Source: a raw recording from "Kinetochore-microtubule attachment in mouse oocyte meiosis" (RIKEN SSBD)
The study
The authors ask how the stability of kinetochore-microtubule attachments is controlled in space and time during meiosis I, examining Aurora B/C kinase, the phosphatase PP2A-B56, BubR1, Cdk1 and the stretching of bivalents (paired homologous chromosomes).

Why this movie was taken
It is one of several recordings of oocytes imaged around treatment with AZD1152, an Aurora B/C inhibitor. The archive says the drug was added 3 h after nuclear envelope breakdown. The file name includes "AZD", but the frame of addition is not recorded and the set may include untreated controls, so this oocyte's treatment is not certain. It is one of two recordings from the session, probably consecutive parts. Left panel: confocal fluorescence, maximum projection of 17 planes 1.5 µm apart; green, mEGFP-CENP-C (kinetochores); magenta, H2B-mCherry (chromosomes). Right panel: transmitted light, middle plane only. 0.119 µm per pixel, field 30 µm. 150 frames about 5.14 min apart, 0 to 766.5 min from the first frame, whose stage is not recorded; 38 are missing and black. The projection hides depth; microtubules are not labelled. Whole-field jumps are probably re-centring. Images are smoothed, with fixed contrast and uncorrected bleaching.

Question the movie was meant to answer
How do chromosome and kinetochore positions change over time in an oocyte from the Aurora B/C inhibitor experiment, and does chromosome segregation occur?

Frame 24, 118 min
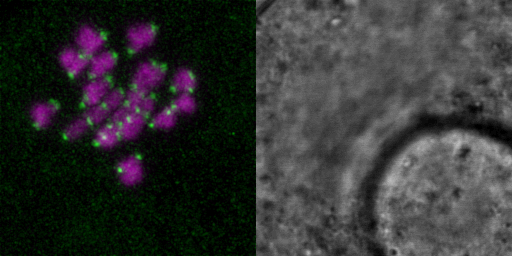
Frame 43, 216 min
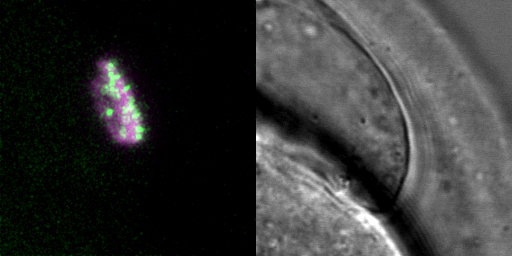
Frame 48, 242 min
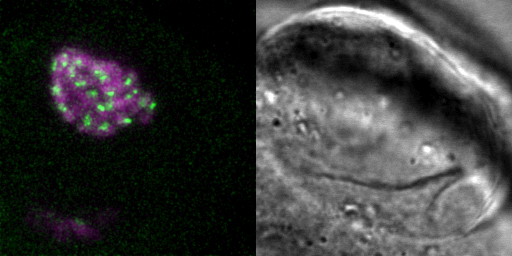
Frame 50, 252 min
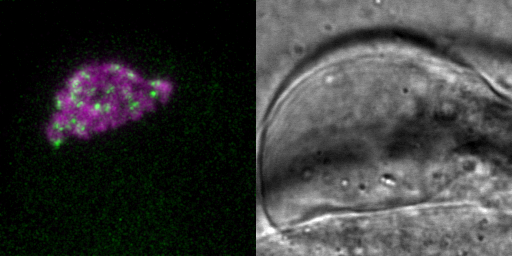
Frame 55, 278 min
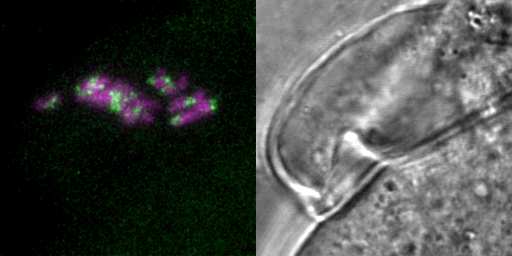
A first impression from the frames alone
Last outlying bivalents join the cluster shortly before anaphase I. Seen: at 118-129 min one bivalent lies to the side and one at the end of the cluster. A bivalent holds that end position in the sampled frames from 0 min onward, although its identity between frames is assumed. By 149 min the side one is no longer separate and the end one touches the group. By 175 min none stands off, and two sets are apart at 180 min. At 118-129 min much of the end bivalent's CENP-C appears to face the cluster, rather than sitting on opposite ends along the shared axis. Inference: these may be late biorientation events, with anaphase waiting until the last bivalent was attached. This order fits a working checkpoint and weakens the notes' idea of premature silencing, even without a tight plate. It could also be chance or a tilt that hides outliers.

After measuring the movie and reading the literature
Outlying chromosome pairs were already lined up
In one mouse egg, two chromosome pairs at the edge of the group moved closer before division, but their attachment sites already pointed along the common axis long before, so the movie does not show that division waited for them to attach.

What cannot be tested comes first. The proposed link between the last outlier joining and the start of division needs several dividing oocytes, depth, and an attachment or checkpoint marker. None is available: one oocyte divides, and none of the three other movies reaches anaphase. The treatment of this oocyte is unknown, and black frames break the tracks.

In mouse oocytes, paired homologues gather at the spindle's equator and stretch toward its poles. The first reader saw two pairs outside the group at 118-129 min, saw them join by 175 min and separated sets at 180 min, and suggested that division waited for their attachment. The outliers and the order are real.

The orientation clue was misread. The end pair's two CENP-C sites do face the group, but one sits on each flank and the line between them follows the common axis. Measured against the other pairs only, the end pair is within 20° in 15 of 17 frames and the side pair in 11 of 12, including frames long before joining. Inward-facing sites are normal for peripheral pairs here and in three of three other movies. So the sites do not look newly oriented at 149-175 min, although alignment alone does not prove attachment.

The approach itself is mixed. From 118 to 164 min the other chromosomes contract by 12% and both outliers come 19% nearer. At 128-139 min, however, both move inward, the side one from 12.0 to 7.6 µm, while the rest does not shrink. That counts against a purely shared compaction; it could be true movement or rotation of a tilted group. The maximum projection could produce part of the joining by itself. The end pair is also slower to stretch, 2.5-2.9 µm at 118-164 min against medians of 3.0-3.3 µm, reaching about 3.5 µm at 175 min. That leaves some room for a late change in the end pair. Against a sharp last step, gaps of 1.2-1.4 µm remain at 164 min, and the end pair had come close at 41 and 87 min and moved off again.

The source paper could not be read beyond its abstract. Nearest known: PMC5665484 cites work in which several misaligned pairs did not change timing; PMC12457643 describes outer pairs stretching later. PMC3220673 shows one pair can delay division in half-oocytes, so a wait is possible in principle.

My judgement: late gathering of pairs already oriented on the axis, about 70% likely. The movie neither supports nor weakens premature checkpoint silencing, and nothing new remains.

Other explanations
(a) Last attachment releases a checkpoint (first reader): about 12%. For: separated sets appear about 40 min after the 128-139 min shift; the end pair stretches most just before. Against: both pairs are aligned long before; gaps of 1.2-1.4 µm remain at 164 min; one event in one oocyte has no power; no Mad or securin reporter.
(b) Rotation or tilt in projection produces much of the apparent joining: about 15% as the main cause, and a likely contributor. For: both outliers shift together at 128-139 min; the shared axis turns over the movie (about -6° to 45° to 35°); the group is nearly round (major/minor 1.06-1.15 after 118 min). Against: the closer state persists to 164-175 min.
(c) The side bivalent was truly off the equator: under 5% as the whole account. For: 6-10 µm displacement along the projected axis. Against: 3.2-3.6 µm stretch along the axis; similar H2B in the two sets.
(d) Threshold or bleaching: under 5%. Two thresholds show the same trend and it is visible by eye.

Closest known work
Nearest: PMC5665484 (opened), mouse oocyte MI. States, citing Lane et al. 2012, that several misaligned bivalents have no impact on timing through MI. Same: relation of alignment to anaphase timing. Differs: a DNA damage study; the cited paper was not found in open search.
PMC12457643 (opened): prometaphase belt and, citing Takenouchi et al. 2024, bivalents moving to the inner equator stretch earlier than those staying outside, which fits the late-stretching end pair. Differs: Kif11 mutants, 3D, no last-outlier-to-anaphase delay.
PMC3898714 (opened): checkpoint response to a few misaligned chromosomes is weak.
PMC3220673 (opened): counter-view; one bivalent can delay anaphase in half-volume oocytes.
Left as new: nothing beyond one more example of late peripheral bivalents.

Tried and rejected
My first draft called the approach mostly shared compaction, using a radius that included the outliers. Measuring the rest alone showed only about 12 of the 19% is shared, with an individual or rotational shift at 128-139 min, so that claim was narrowed. Structure-tensor axis: coherence too low (0.05-0.25). Plate tilt from aspect ratio: a thick plate and a tilted plate cannot be told apart. Counting all 40 kinetochores: only 41-47 overlapping spots at 149-175 min. Automatic pairing is poor in frames 14, 18 and 19 (reference R 0.49-0.61), and at 154, 164 and 175 min too few other bivalents are isolated (0-1) for a reference axis.

